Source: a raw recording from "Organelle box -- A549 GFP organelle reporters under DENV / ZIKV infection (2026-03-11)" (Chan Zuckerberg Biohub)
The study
Live A549 human lung adenocarcinoma cells, each well carrying one GFP-tagged organelle marker, were imaged in 3D every 6 h on a spinning-disk confocal, in two uninfected wells, one Dengue-virus well and one Zika-virus well.

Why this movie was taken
It is one of many fields in a systematic collection, not chosen for what it shows, and may be uneventful. This is an uninfected control field from well A4. Left panel: GFP-tagged RPL36, a marker for ribosomes, as the archive's maximum projection, which may not span the whole cell depth; shown with gamma 0.7 and fixed contrast, so the brightest parts can saturate. Right panel: label-free phase of the same field, one plane only. No channel reports infection; the machine-predicted nucleus and membrane channels are not shown. Scale 0.353 µm per pixel. Only 4 frames, at 0, 6, 12 and 18 h after the first frame; in infected wells filming began a few hours after virus was added (exact time not given). Cells can move, divide or detach unseen between frames. No correction for bleaching, drift or focus was added. Fields of one well may overlap.

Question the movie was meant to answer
How do the distribution and brightness of the RPL36 signal, and the cells' shape, number and position, compare across 18 h without virus?

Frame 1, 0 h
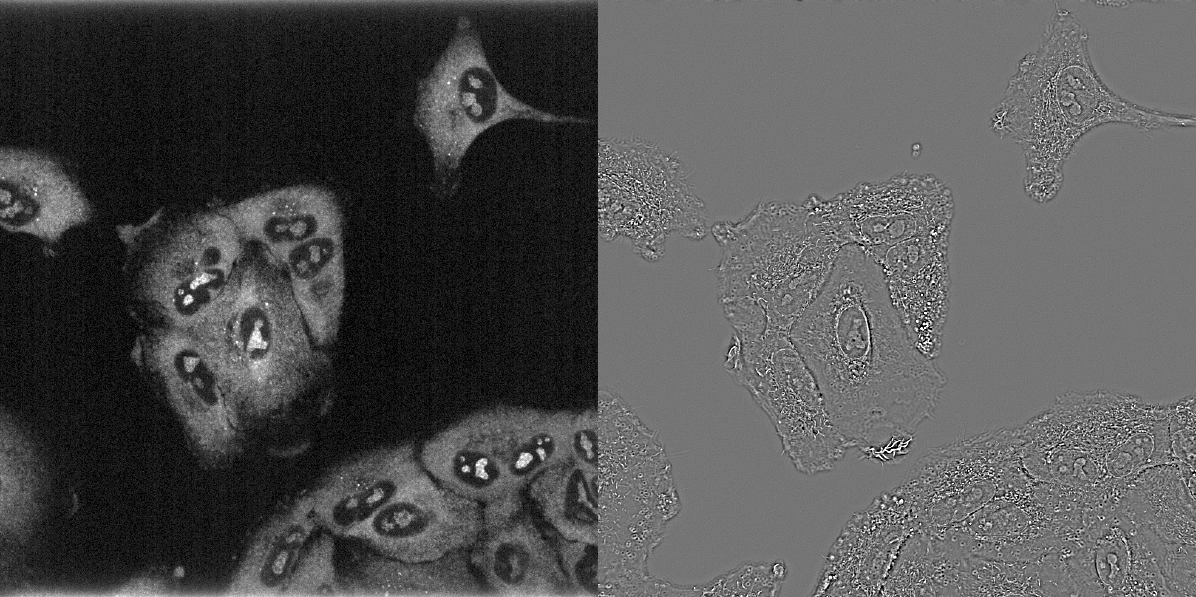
These A549 cells are building and using ribosomes. RPL36 is a protein of the large (60S) subunit. From other work, it is made in the cytoplasm, imported into the nucleus, assembled with rRNA in the nucleolus, and exported in pre-60S particles to join the translating pool. The GFP tag therefore shows both ends of this route: bright, lobed nucleoli where subunits are built, and a diffuse cytoplasm filled with ribosomes too small to resolve. The nucleoplasm between them stays dark, as expected if free RPL36 and exporting subunits are sparse there.

The cells look like an interphase population: nuclei are intact, nucleoli are also visible in phase, and no cell is rounded for mitosis. A compact island of about five cells sits apart from a larger sheet, while a solitary cell extends a long, thin process. The island's central cell spreads a broad lamella whose margin carries little RPL36 signal, probably because it is thin or partly outside the projection. Nucleoli differ in brightness between neighbours, which could reflect ribosome production, tag expression or depth. The few puncta near nuclei are unidentified, perhaps lysosomes or tag aggregates.

Without virus, the next 18 h will show how much this pattern, and the cells' growth and movement, vary on their own.

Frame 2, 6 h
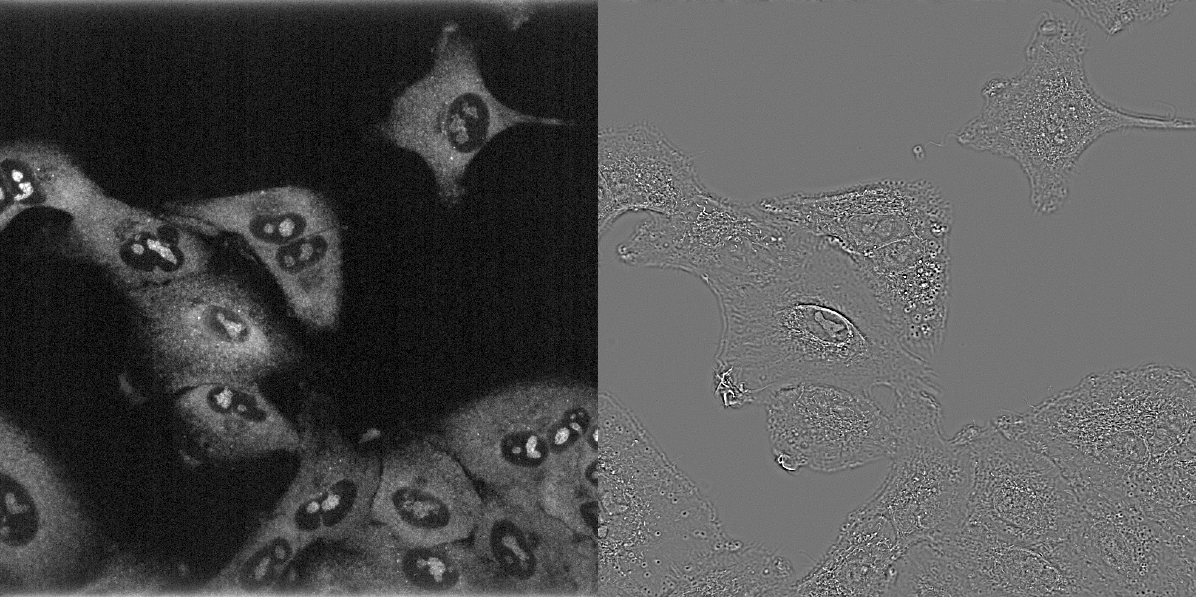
Over these 6 h the epithelial cells remodel their contacts by crawling, while RPL36 keeps its nucleolar and cytoplasmic pattern but dims per unit area of cytoplasm by about 15%. Cell-covered area grows slightly, so flattening could contribute, as could bleaching or a focus change. The island's upper-left cell now meets its neighbour at the left edge, its nucleus having moved about 23 µm, and thin cytoplasm bridges the island to the sheet below, so the "apart" island of the first note is now joined at both ends. The central cell has turned: its nucleus lies obliquely and its lamella shows fine striations in phase, possibly actin bundles under tension. The cell below it has moved about 18 µm, less than one nuclear length, toward the sheet and become more compact.

The gap in RPL36 between the central cell and the nearly stationary pair still contains lamella in phase, supporting ribosome-poor or out-of-projection cytoplasm rather than full separation.

Most nucleoli keep recognisable shapes, suggesting continuous organisation through interphase, though they do not change brightness together: those of the pair's upper cell brighten while the solitary cell's fade as its nucleus enlarges by about a fifth. Depth could contribute to both. The central cell's nucleoplasm rises from about a quarter to nearly half of the surrounding cytoplasmic signal, probably from depth overlap. No division or death is visible, and the solitary cell keeps its long process.

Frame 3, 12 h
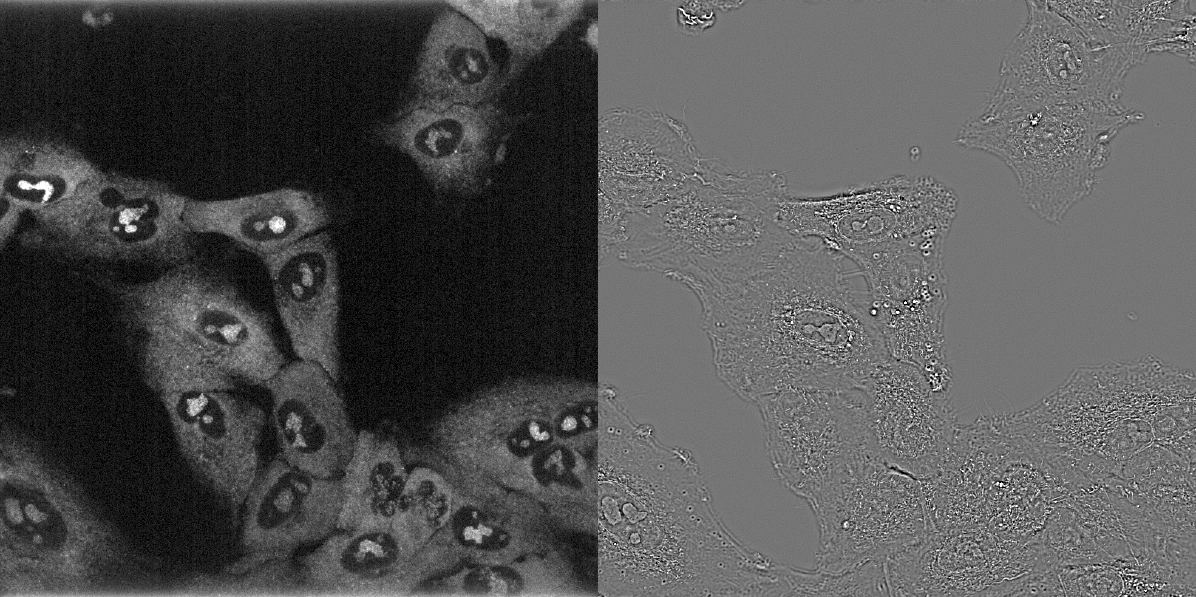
The culture keeps growing as well as moving: at least one cell has probably divided since 6 h. In the sheet, two small, lobed nuclei now lie side by side in cells with brighter cytoplasm than their neighbours, their RPL36 broken into many small foci instead of a few large nucleoli. In other cells, nucleoli disassemble in mitosis and re-form afterwards as small prenucleolar bodies coalesce (PMC5705821), so these are likely recent daughters, although mitosis itself was missed. The solitary cell has lost its long process, and two cells occupy its place. Their nuclei, about 155 and 175 µm² against 255 µm² for the single nucleus before, and their similar, rather low cytoplasmic RPL36 make division the likelier reading. A separate, brighter cell has entered beside them from the edge where only a rim showed at 6 h, so arrival of one of the two is not excluded. If they are daughters, their already consolidated nucleoli suggest an earlier mitosis than that of the sheet pair.

Sheet cells have apparently moved up to fill the bridge to the island. In the island's pair, the nuclei have separated and the lower cell has elongated to meet these arrivals. The central cell's nucleoplasm is darker again, which fits the depth-overlap reading. Phase still shows lamella in the RPL36-poor gap beside it. Other nucleoli remain compact and bright, so ribosome assembly probably continues alongside growth.

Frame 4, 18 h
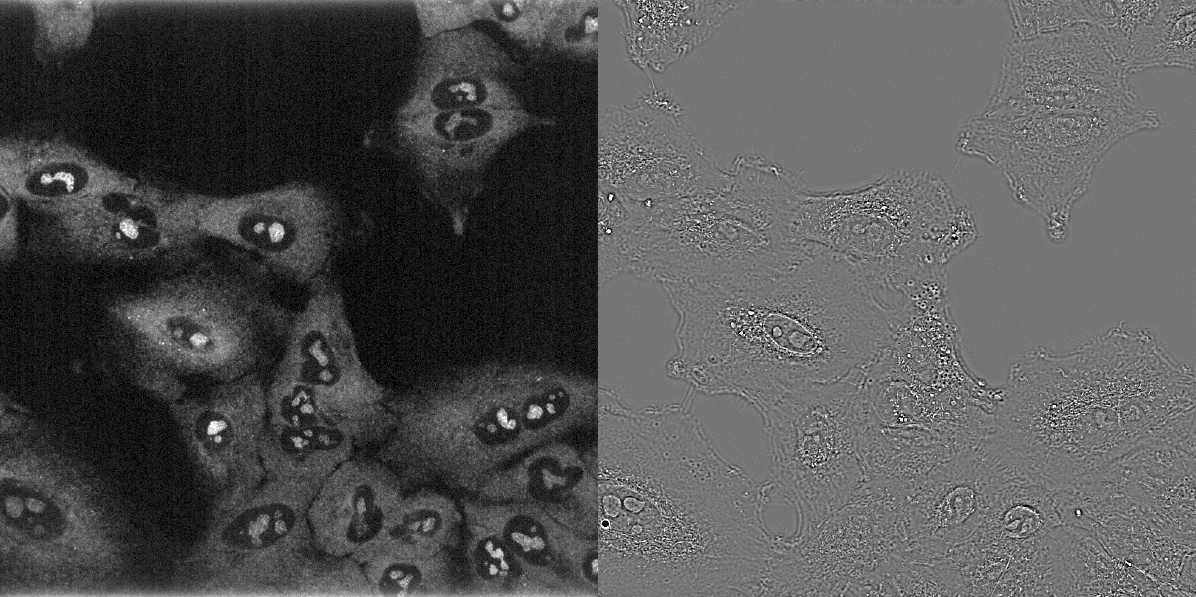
The culture keeps adding cells, and young nuclei rebuild their nucleoli. The sheet's likely daughters, if tracked correctly, now hold fewer, larger RPL36 bodies instead of scattered foci, supporting the early-G1 reading, although their nuclear outlines remain irregular. Next to them, two closely apposed nuclei of about 130 and 160 µm², with several nucleoli each, stand where one nucleus of about 225 µm² stood at 12 h. That cell has probably divided, with mitosis missed again, but rearrangement could also pair two nuclei.

The lower cell of the island's pair has shifted toward the sheet, its nucleus moving about 30 µm and leaving a narrow upper tail, with the vesicle-rich strip in phase still along its edge. The island also reaches the large lower-left cell: in phase their margins now touch, breaking the long open channel of 12 h into small enclosed gaps. The central cell now concentrates RPL36 around its nucleus while phase shows a broad lamella, so its edge is probably thinning as it spreads. Its nucleoplasm again looks less dark against the cytoplasm. The upper pair's nuclei have drawn together, without settling their origin.

Elsewhere nucleoli stay compact and bright while cytoplasmic RPL36 per unit area falls further. Without virus, cells here still divide, probably, and rearrange and change RPL36 brightness; flattening may explain the dimming, but thickness, focus and bleaching are not separated.

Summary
These A549 cells keep building ribosomes in nucleoli and filling their cytoplasm with them while they crawl, spread and probably divide. At every time, RPL36 marks bright nucleoli and a diffuse cytoplasm, with a darker nucleoplasm between, as expected for large-subunit assembly and use.

At 0 h, a five-cell island and a solitary cell lie apart from a sheet. By 6 h, the island's cells reach a left-hand neighbour and the sheet. By 12 h, cells fill that bridge, and two lobed sheet nuclei carry many small RPL36 foci, probably early-G1 daughters rebuilding nucleoli. The solitary cell's place holds two cells with smaller nuclei, more likely from division than arrival.

By 18 h, the likely daughters hold fewer, larger RPL36 bodies, and another close pair of nuclei has replaced one beside them. The island also touches the large lower-left cell, breaking the open channel between them into small gaps. The central cell's RPL36 is more perinuclear over a broad lamella. This could reflect a thickening cell centre as well as the thinning edge I suggested earlier. No mitotic figure was caught.

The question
The movie answers this partly. All four frames show the same nucleolar and cytoplasmic RPL36 distribution, but the typical cytoplasmic signal falls by about 30% over 18 h. RPL36-covered area rises by over 40%, so the summed signal stays nearly level or rises slightly. That fits cells spreading thinner, but bleaching and focus are not excluded. Three other uninfected fields dim less, by roughly 8 to 15%, as they fill. Nucleoli do not dim together: some brighten and some fade. Shape changes clearly: the solitary cell loses its long process between 6 and 12 h, and island cells elongate or spread. Movement continues throughout: nuclei that can be followed shift by a median of about 10, 7 and 10 µm in the three intervals, and up to about 30 µm. Visible nuclei rise from roughly 16 to about two dozen, but crossing at the edges and focus inflate that count. Six-hour gaps leave divisions and identities inferred, and a few fields cannot define the uninfected range.

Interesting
1. The island's upper-left cell carries a round, RPL36-poor body, roughly 6 to 9 µm wide, beside its nucleus at all four times. It is about as dark as the nucleoplasm and touches the nucleus from 6 h. It could be a micronucleus without a large nucleolus, a nuclear lobe or a vacuole. Confidence is good that it persists, low for its identity. DNA and lamin staining with the full z-stack would distinguish these.

2. The central cell's nucleoplasm reaches about 45% and 40% of the surrounding cytoplasmic signal at 6 and 18 h, but only about a quarter at 0 and 12 h. Sharpness in phase does not explain this, because the nucleus is also sharply outlined at 0 h. The cell may alternately thicken and flatten, the sampled depth may differ, or RPL36 may really rise in the nucleoplasm. Confidence is moderate for the pattern, low for its cause. Single z-slices and a volume dye would test it.

3. The lower cell of the island's pair keeps a vesicle-rich region in phase at all four times, and carries it along when it moves. The vesicles could be lysosomes, lipid droplets or lamellar bodies, which A549 cells are reported to form after about three weeks in culture (PMC5085087). The pattern is fairly certain, the identity unknown. LysoTracker, BODIPY and electron microscopy would identify them.

